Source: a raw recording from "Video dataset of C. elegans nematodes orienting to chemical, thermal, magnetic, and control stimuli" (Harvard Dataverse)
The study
The authors film groups of wild-type C. elegans in chemical, thermal, magnetic and control conditions, one movie per assay, to obtain animal centroids and compare how worms migrate under each stimulus.

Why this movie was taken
It is one of the repeated thermotaxis assays. Nominally 20-30 day-1 adult N2 worms, raised at 25 C, are placed together in a droplet at the centre of a 10 cm square of agar, at about 23 C in a 0.5 C/cm gradient (20 to 25 C edge to edge) present throughout. They can crawl away only once the droplet is absorbed; that time is not recorded. Gradient direction in the image is unknown. Unlabelled greyscale view; worms are small bright curves that merge when clumped and may leave or re-enter. Only the central ~36 mm is seen (roughly 56 µm/pixel, inferred). 360 frames, 5 s apart, about 30 min (inferred; no timestamps). Undulations are not resolved. Background subtraction dims stationary worms and leaves dark halos around clumps; fixed marks are taken to be plate features, reflections or pen marks.

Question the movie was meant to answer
How do worms move from the release point in a thermal gradient, and do their paths share any direction?

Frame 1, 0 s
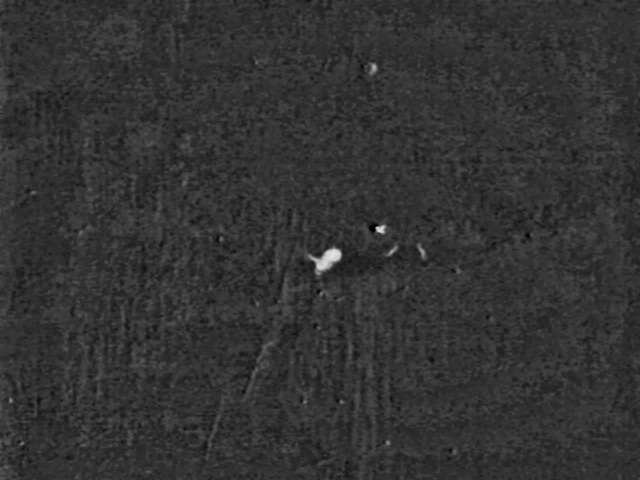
This system is a group of adult *C. elegans* crawling by body-wall muscle undulation and steering by temperature. In other work, the paired AFD neurons sense changes of hundredths of a degree through receptor guanylyl cyclases and cGMP-gated TAX-2/TAX-4 channels. Their set point follows cultivation temperature, and AIY and other interneurons use their output to bias runs and turns. A 1 mm worm spans only about 0.05 °C here, so it probably compares temperatures over time as it moves. Raised at 25 °C and released near 23 °C, these worms might be expected to drift toward warmth, although warm-seeking is often weak and depends on feeding state. The assay tests whether their paths share such a bias.

Most of the worms are probably still at the release point, packed in a bright clump about 2 mm long whose members cannot be counted. Droplet surface tension may be holding them together, and a slender body-like projection at its margin suggests a worm extending outward. Two separate worm-sized curves, a few millimetres away on the same side, suggest a few animals are already free on the agar. One frame shows neither their heading nor any preference, and with the gradient axis unknown, their position cannot be read as thermotaxis.

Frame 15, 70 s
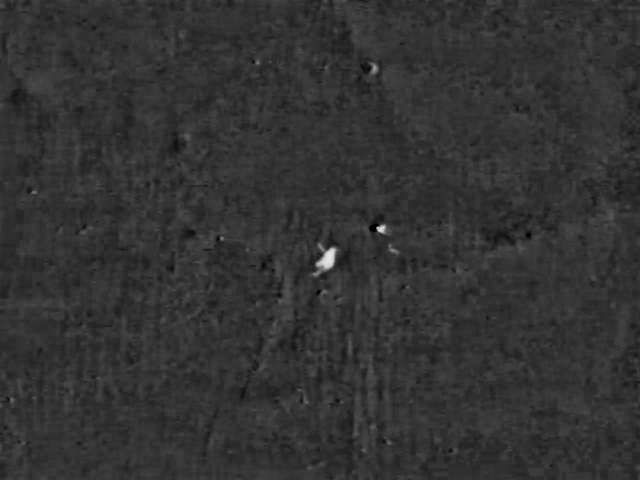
The worms are active, but none is seen to leave the group. The farther free worm crawls in a wide arc, turns back between about 25 and 35 s, is still just clear of the clump at 65 s and touches it by 70 s, when the slender body at that edge is probably the same animal. It covers roughly 9.5 mm at about 0.15 mm/s, a normal crawling speed, so it is fully mobile on the agar. A displacement of 5 to 6 mm spans at most 0.3 °C, so this one curved return could be ordinary search, a response to cues from the other worms, or thermal steering. N2 worms usually aggregate weakly, which makes attraction less certain.

The other free worm changes posture repeatedly but stays within about a body length, suggesting reversals and turns, or residual liquid that denies it traction. Within the clump, one projecting body retracts by 25 s and another extends from 45 s, so its members are alive and bending, probably still held by the droplet's surface tension.

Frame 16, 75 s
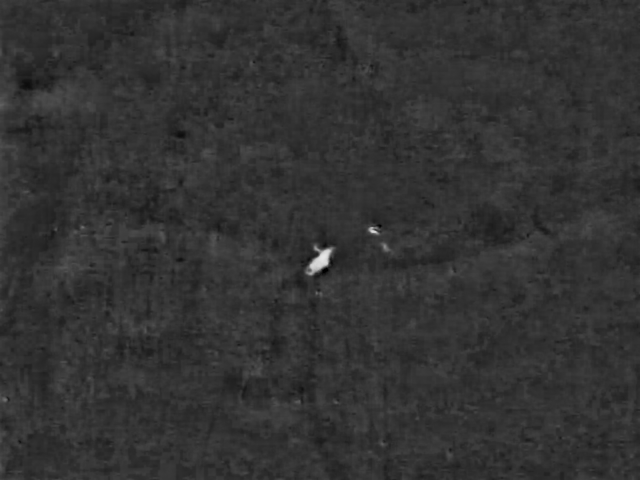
Over these 5 s the worms keep bending without dispersing, and nothing visible here counts as steering. The clump, the free worm and several small plate marks shift the same way by about 0.4 mm. That is best explained by the plate or camera settling, not by a shared thermotactic run.

Beyond that shift, the clump changes shape. The slender body at its upper margin goes from nearly straight to hooked while still attached, as if the worm were bending with part of its body held among the others. At the opposite end, the thin extension seen at 70 s gives way to a rounded lobe around a small dark gap, possibly a body curled back on itself. Alternating dorsal and ventral muscle contraction could produce both changes, with residual liquid probably still preventing departure.

The free worm, a short faint streak nearly 4 mm from the clump, makes no progress beyond the shared shift, consistent with pausing, turning or poor traction. The brighter curved object beside it is a plate mark: it has sat there unchanged since 0 s and moves only with the plate.

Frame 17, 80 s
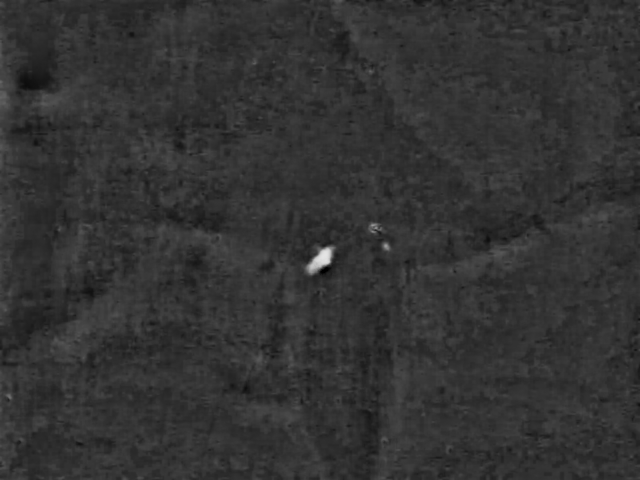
The worms stay at the release point, and no animal starts a run in these 5 s. The clump keeps its position, length and orientation, as expected if residual liquid still holds its members together.

The slender worm at the clump's margin may have folded back against the others: its hook is reduced to a faint stub. The small gap at the opposite end has also closed, which could be a curled body pressing inward. Either would fit worms still bending against surface tension. However, the picture softens and a small plate mark near the clump fades too, so lost contrast could explain both changes.

The free worm, nearly 4 mm away, stays within a fraction of a body length of its last position and shortens from a streak to a compact spot. It could be curling or pausing, but its posture is not resolved in this softer picture. Neither would show a thermal choice: without displacement, it samples almost no temperature change. The fainter ring-like object beside it is the plate mark, not an animal.

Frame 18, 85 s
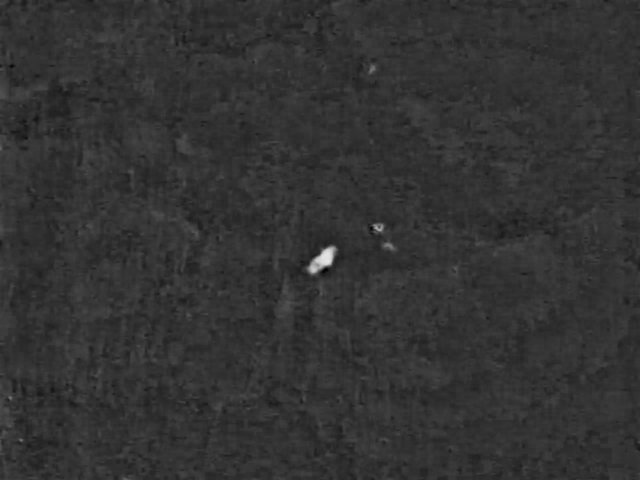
The worms remain gathered at the release point, and none is seen to start a run. The clump, the free worm and the plate marks all shift about 0.1 to 0.2 mm the same way, again better explained by the plate or camera moving than by shared thermotaxis.

Within the clump, a thin dark line reappears across the end where the gap had seemed to close. This favours lost contrast at 80 s over a curled body pressing inward. The slender worm's hook does not return, so that worm may now lie folded against the others, while the opposite end tapers slightly, perhaps as a body pushes outward.

The free worm stretches back into a short streak without advancing, so it is bending in place, consistent with turning or poor traction. A faint spot about 11 mm from the clump is not a departure: it has been there since 0 s and moves only with the plate, as a fixed mark would.

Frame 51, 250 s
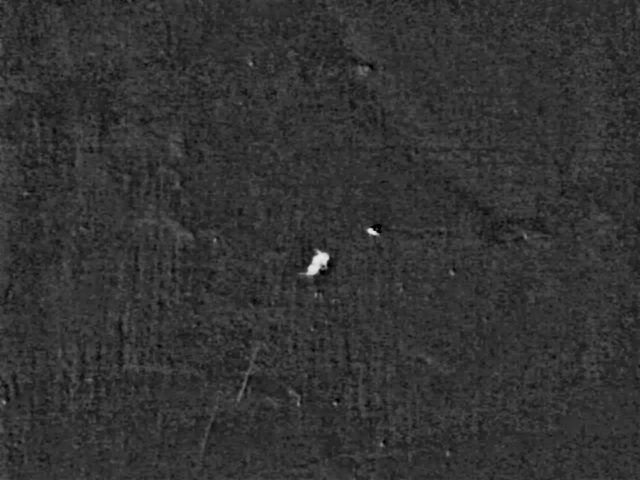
The last free worm rejoins the others, so by 135 s every visible animal is at the release point. After lingering since 0 s about 4 mm from the clump, it sets off at about 105 s, accelerates to roughly 0.2 mm/s after 115 s, swings round the near side of the clump and merges with it from below. It needed no help to crawl, so its earlier stalling was probably pausing and turning rather than lost traction. This is the second free worm to return and neither was held, so chemical or contact cues from the group, or chance re-entry into residual liquid, could explain both; a 4 mm path spans at most 0.2 °C.

No member of the group starts a run by 250 s. Within the clump the worms keep bending: a body curls at the upper end at 115 to 125 s, the outline becomes lobed by 140 s, a slender extension recurs at the lower end, and by 250 s another projects from the top while a loop-like bulge encloses a gap at the side. The absorbing droplet may be releasing parts of bodies before whole worms can pull free, although the sharper picture at 250 s also helps reveal them. A shift of about 0.3 mm at 250 s is shared with the plate marks.

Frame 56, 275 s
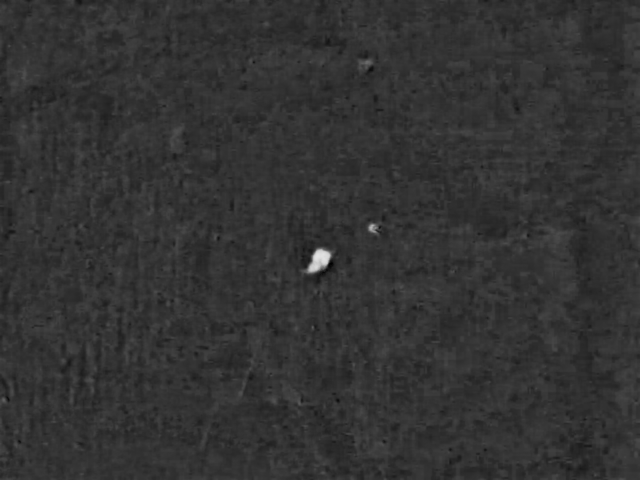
The worms stay gathered at the release point and none starts a run, but the bodies within the clump keep rearranging. By 255 s the projection at its top and the loop around the side gap are no longer distinct, leaving a more compact upper end. A short point then appears at the upper right by 265 s, and a faint one remains there at 275 s. The slender extension at the lower end persists, though shorter and fainter. This fits worms bending out and being drawn back, probably by residual liquid. It weakens any idea that the projections at 250 s marked the start of dispersal, although the softer picture may hide thin bodies.

The nearby object changes from a bright-and-dark pair to a small arrowhead without travelling, and the distant mark above it also changes appearance in place. That supports plate marks altered by small shifts and background subtraction, not crawling worms. With no worm sampling new temperatures, the gradient response remains untested.

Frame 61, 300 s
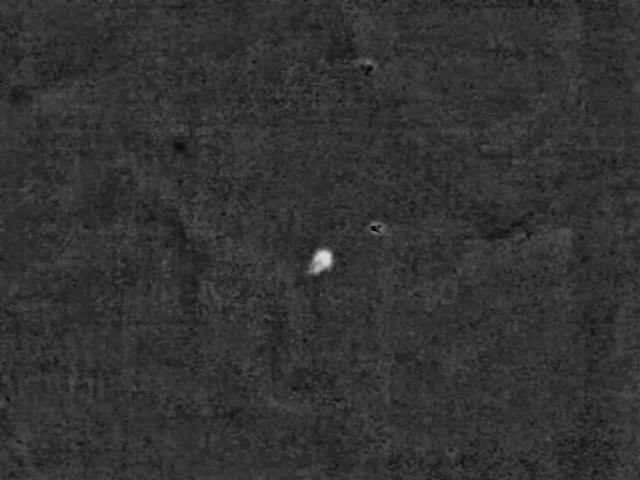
The worms are still held together at five minutes, with no run visible, but their packing keeps changing. A notch or gap opens near the lower end of the clump at 280 s. By 290 s that end has broadened to a flatter base with a short corner point, and by 295 s the whole outline is compact. Bodies bending and sliding against one another could produce this repacking without any net travel, as expected if a film of liquid still binds them.

At 300 s the lower part is dimmer and mottled while the upper part stays bright. Worms may be thinning out or loosening there, but the picture is also softer and grainier, and background subtraction can dim bodies that hold still, so this is not yet evidence of release.

The nearby object gains a dark centre without travelling, further support for a plate mark. No animal provides a path that could reveal thermal bias.

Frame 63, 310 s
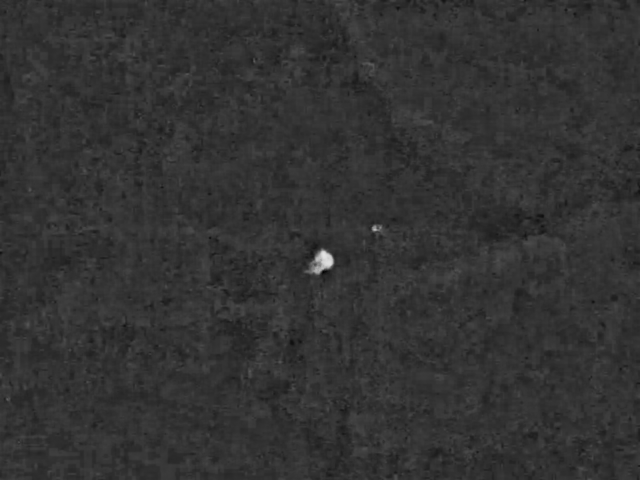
The worms remain together at the release point, but one side of the group now looks more loosely packed. The mottled lower part persists at 310 s in a sharper picture, which weakens my suggestion that softness and grain alone produced it at 300 s. The rest of the clump forms a dense, rounded lobe, set off by a notch. Separate bodies with small gaps between them could give this texture as the liquid film thins unevenly, although background subtraction dimming still worms there remains possible.

From the loose side, a slender point reaches outward about 0.2 mm farther than at 300 s, probably part of a worm bending or pushing out. Similar projections have withdrawn before, and no whole animal separates, so this is not yet dispersal.

The nearby object and the distant mark again change contrast without travelling, as plate marks would. Thermal steering is still untested.

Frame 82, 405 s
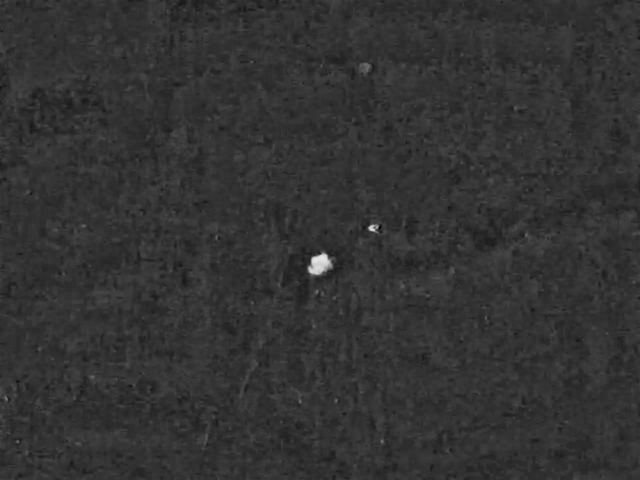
The worms are still bound together at almost seven minutes, and the side that looked loosely packed has closed up again instead of releasing animals. The slender point there persists through 340 s, when another projects from the opposite upper corner, but both are largely drawn in by 360 s. The group is then rounded around a small internal gap, which is no longer clear at 375 s. A slender body swings out from the upper side at 400 s and has curled into a faint loop by 405 s, when the formerly mottled end is bright and hooked. Worms sliding and curling inside a residual film would explain this turnover, so my suggestion of uneven thinning at 310 s now looks less likely than temporary rearrangement.

No animal leaves. A faint streak below the group, longer than a worm, has been in place since the start, so it is a scratch or old track rather than a crawler. The shift of about 0.1 mm at 405 s is shared with the plate marks, so it carries no thermal meaning.

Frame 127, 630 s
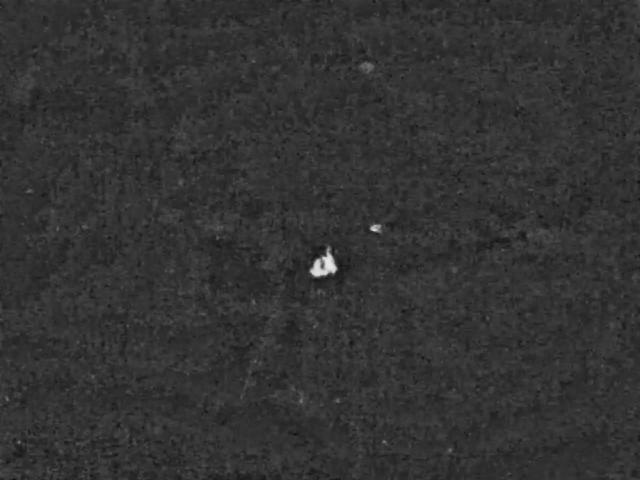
One worm gets clear of the group for the first time in the movie, but only briefly. The group is smooth and lobed at 440 s, and by 460 to 480 s slender bodies break its outline. It narrows to a taper at 520 s and by 545 s raises two long bodies. From 560 to 570 s one of these lies detached about 0.4 mm beyond the edge, coiling and uncurling, and at 575 to 580 s it is again joined to the group, which looks compact with short points at 590 s. By 630 s the group encloses a gap about 0.5 mm long, and a process of similar length, probably the head or tail of a worm, extends from its top.

The muscles are therefore strong enough to pull a body out, but not yet to carry it away. In other work, capillary forces on a wetted worm far exceed its weight, so a film spreading just beyond the group could draw an escaping worm back; the worm could also have turned back itself. The more ragged outline may mean this film is draining, although the compact group at 590 s shows no steady loosening. Mutual clinging is less likely in N2.

The faint streak below stays put. A step of under a millimetre crosses about 0.05 °C at most, so thermal steering remains untested.

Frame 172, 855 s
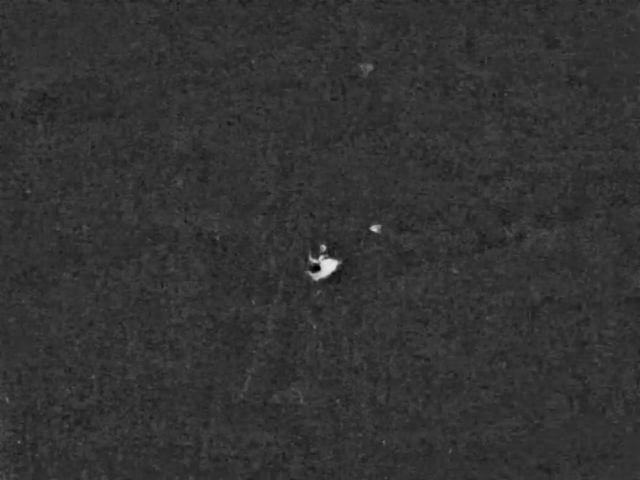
The group is beginning to open up, and worms now slip clear for seconds at a time, though none has yet crawled away. The worms are packed with short points at 670 and 705 s, then send two bodies up around a gap at 740 s. These partly draw in by 780 s, but by 820 s bodies project on several sides. At 825 and 830 s one lies detached just beyond the edge, first coiled and then stretched, and at 835 s it touches the group again. At 855 s the group is an open C around a cavity about 0.6 mm wide. The cavity is darker than bare agar, which is consistent with worms having vacated the spot, since background subtraction can darken such places.

Just above lies a ring about 0.35 mm across, roughly what a 1 mm worm makes when coiled. It was a stretched body still linked to the group at 845 s and shows no resolved link at 850 and 855 s, so it is probably a second worm coming free, or one joined by a part too thin to see.

The larger gaps favour a draining film that resists bending less, although 780 s shows that loosening can reverse. A shift of about half a millimetre spans only some 0.025 °C, so no thermal bias can be read.

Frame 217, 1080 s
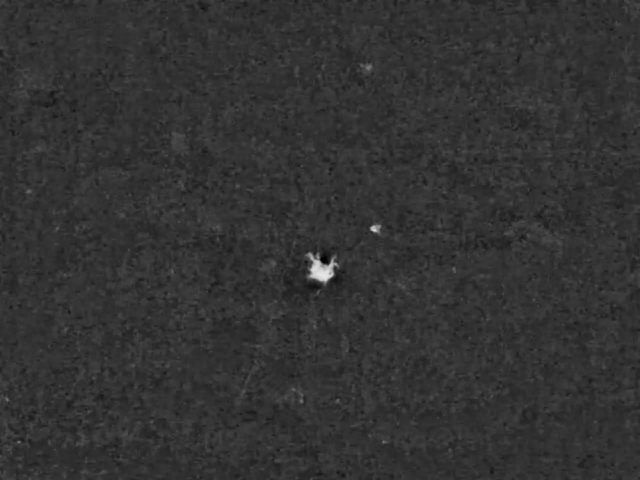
The group is still held at the release point after 18 minutes, but it now opens and closes repeatedly instead of loosening steadily. The cavity seen at 855 s shrinks by 890 s, and the worms are compact at 930 s. They open upward with projecting bodies at 970 and 1005 s. From 1010 to 1020 s one worm lies clear above the group, about 1.7 mm from its centre, and is back among the others by 1025 s. The worms pack together at 1040 s, and by 1080 s raise several slender processes around a new gap about 0.6 mm wide.

The ring suspected of being a freed worm has merged with the group by 860 s, so it was either a bent body still attached or a worm that separated and returned; it was not a departure. The excursion at 1010 s shows that such separations do occur and end within seconds.

The new dark gap overlaps ground that bodies covered at 855 s, while the old cavity has filled, supporting the idea that dark patches mark recently vacated spots. Strong bending opposed by capillary pull could produce these cycles, though entanglement or mutual attraction could contribute. Nothing yet tests thermal bias.

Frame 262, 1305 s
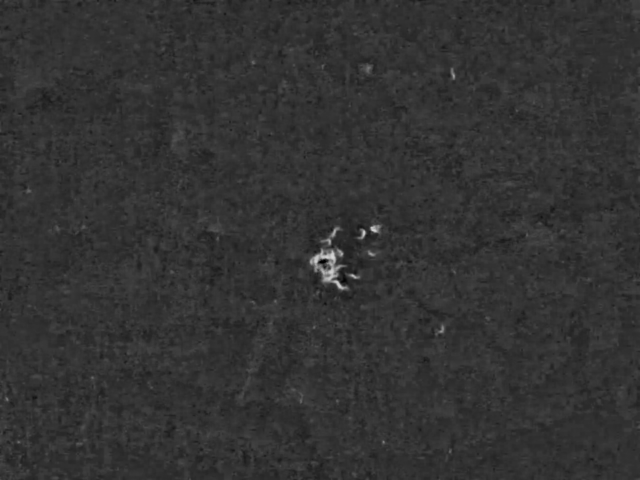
Worms are finally leaving the release point. One lies clear by 1085 s, hovers within about 2 mm of the group's centre, and is back at the group's edge at 1120 s. A worm, probably the same one, then leaves at 1125 s and keeps going. By 1155 s three worm-sized curves lie clear, although the nearest is no longer separate by 1170 s. By 1305 s the remainder is an open mesh of separately visible bodies, with about half a dozen worms outside it. The film has probably drained enough for bending to grip the agar and push worms forward. Such quick separation makes entanglement or strong mutual attraction less likely.

If the identities hold, the first worm out covers about 4 mm between 1190 and 1230 s (0.1 mm/s), barely advances until 1270 s, then runs again and ends about 13 mm away. Another turns back for about 15 s, then runs and stalls about 7.5 mm out. This resembles runs broken by pauses or turns, the step that AFD–AIY signalling can bias.

Both leave from the same side, as do most nearby worms, but their headings differ by about 85°. Uneven drainage could explain the shared side as well as thermotaxis could. Even the farther worm has crossed at most 0.65 °C.

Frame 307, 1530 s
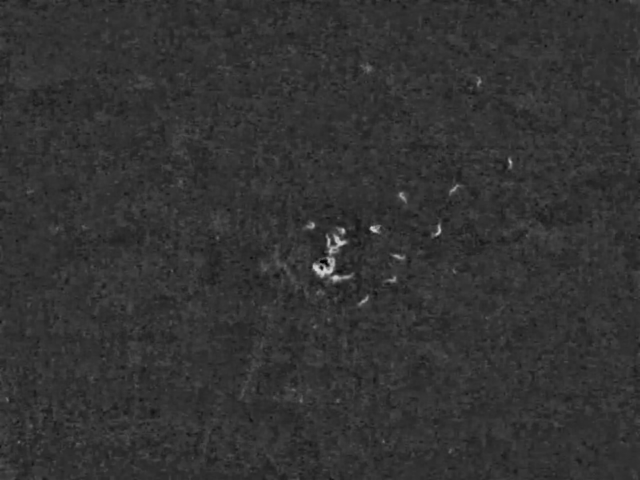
Dispersal is speeding up as the remaining film loses its hold. The group breaks into loose, separately bending bodies by 1490 s, and by 1530 s only a compact ring and a small chain of worms remain near the release point. About nine worms are clear of them.

If identities hold, the worm that had stalled 7.5 mm out was only pausing. It curves across the plate at about 0.07 mm/s on average until 1455 s, then nearly stops, looking coiled at 1490 s. The farther worm reaches about 16 mm at 1410 s, wavers there at the edge of view until 1445 s, then comes back about 3 mm. The headings of these two from release, once 85° apart, now differ by about 20°.

Most free worms occupy that same side, so a shared direction is emerging. Warm-seeking, in which AFD–AIY signalling biases turns, would fit, but so would uneven drainage or chemical cues. One worm does leave on the opposite side, about 2.5 mm from the group's centre at 1485 s, and loops back round it by 1530 s. A faint branching pattern that stays on the agar there is probably a crawling trail. That side is therefore passable, which weakens a simple barrier of liquid as the reason for the shared direction. The turns are not consistently outward, and without the gradient axis, thermotaxis remains unproven.

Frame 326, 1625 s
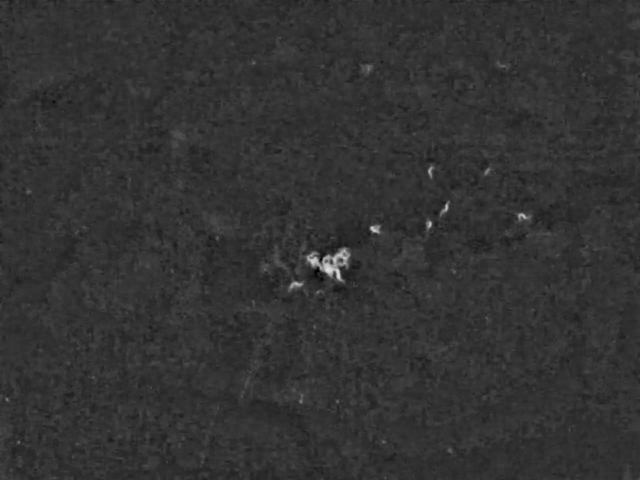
Dispersal reverses near the release point. Around five free worms lay close to it at 1530 s. One of them crawls outward and joins the distant worms by 1620 s, but the others drop away one by one while the group grows from a ring and chain into a broad mesh at 1595 s, then a tighter, looped cluster at 1625 s. Several have probably crawled back in. My claims that dispersal was speeding up and attraction was less likely now look too strong: leftover liquid could recapture worms, or contact and chemical cues could draw them back.

Farther out, six worms remain on the same side, within roughly a 35° sector, but they do not keep advancing. If identities hold, two crawl outward at about 0.13-0.17 mm/s until 1560 s. At least one worm then moves back toward the group by about 2.5 mm after 1610 s. The farthest, fainter than the rest, stays about 15 mm out from 1605 s, at most 0.75 °C from its start; the next is about 11 mm out. Shared location with reversing paths fits local search, or weak thermal bias on turns, better than a sustained warmward run. Another worm now lies just on the opposite side.

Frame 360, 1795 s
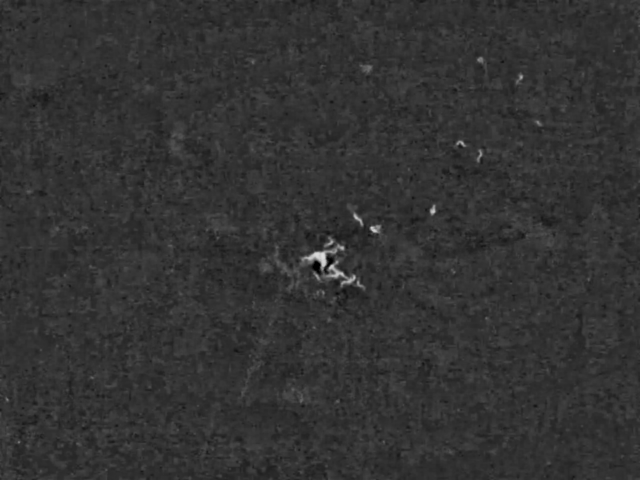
The worms that get away keep to one side, but as the movie ends they are searching within it rather than running steadily. At 1795 s, about seven free worms lie within a roughly 30° sector. The farthest is some 15 mm out, at most 0.75 °C from its start. Two or three stay 11 to 14 mm out through 1740 s, and another loiters 6 to 7 mm out. This suits frequent turns with a weak outward bias, which AFD–AIY signalling could supply.

Two outer worms touch from 1755 to 1765 s and are apart by 1770 s, so contact need not cause clumping. That favours leftover liquid over attraction in holding the group, which again opens around dark gaps with long arms. The worm on the opposite side approaches it and is gone by 1680 s, and bodies emerging below it are no longer separate by 1795 s; they probably rejoined. Escape thus persists on only one side, as warm-seeking would predict, but uneven liquid or chemical cues could do the same. Without the gradient axis, thermotaxis is unproven.

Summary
Worms crawl by alternating dorsal and ventral muscle contraction. In other work, AFD neurons sense temperature changes as the worm moves, and AIY and other interneurons bias runs and turns. Here a physical restraint, probably the unabsorbed droplet, set the timing. At 0 s most worms were clumped. Two were free nearby, and both went back: one crawled about 9.5 mm at roughly 0.15 mm/s and reached the clump by 70 s, the other ran at about 0.2 mm/s and merged by 135 s. Bodies then bent out and drew back, and single worms slipped clear for seconds (560-570, 825-830 and 1010-1020 s) before returning. The first lasting departure came at 1125 s. Three worms were clear by 1155 s, and about nine by 1530 s. Several then seemed to rejoin the group by 1625 s. Others ran at about 0.07-0.17 mm/s, paused and turned back. By 1795 s about seven occupied one side, the farthest some 15 mm out, while an open, branching group remained at the release point.

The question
Partly. After long confinement, worms leave through runs broken by pauses and reversals, and the escapees share a side. Two tracked headings from release narrow from about 85° apart to 20° by 1530 s, and the clear outer worms lie within a sector of roughly 35° at 1625 s and 30° at 1795 s. In the last five minutes all detected worms beyond about 4 mm lie in one half of the view (mean-direction strength 0.96, where 1 is identical). Two no-stimulus controls, whose worms were crawling within the first minutes, spread to all sides (0.14 and 0.45). The shared side is thus stronger than in those controls, but not shown to be thermal: three other thermal assays vary (0.57, 0.65 and 0.17), few worms escaped, positions of the same worms are not independent, no worm crossed more than about 0.8 °C, and the gradient axis is unknown. Prior work also found weak cold-seeking, not warm-seeking, below the cultivation temperature [PMC1450292]. Uneven liquid or chemical cues could also favour one side, although a worm did crawl on the opposite side and loop back.

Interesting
1. Release looks like repeated failed escapes followed by a threshold. Worms detach at least three times from 560 to 1020 s and return within seconds, then leave for good from 1125 s. Muscle force may finally exceed capillary hold. Moderately confident in the sequence, less in the cause. Vary droplet volume, blot the liquid, or compare muscle-weakened mutants, filming at higher resolution.

2. Worms return to the group: two by 135 s, and probably several between 1530 and 1625 s. Residual liquid may recapture them, or chemical cues attract them. Two outer worms that touch at 1755-1765 s are apart by 1770 s, so contact alone need not bind them. The early returns are fairly secure, the later ones less so, and the cause is uncertain. Compare dry and wet release spots, with and without worms, and pheromone-deficient *daf-22* worms.

3. Two or three worms stay 11 to 14 mm out through 1740 s. They could be searching locally, pausing, or responding to temperature or a plate feature. Low confidence, as identities are uncertain. Track individuals with the gradient rotated, reversed or absent, and test *gcy-23 gcy-8 gcy-18* mutants, which lack AFD calcium responses and thermotaxis [PMC9725164].

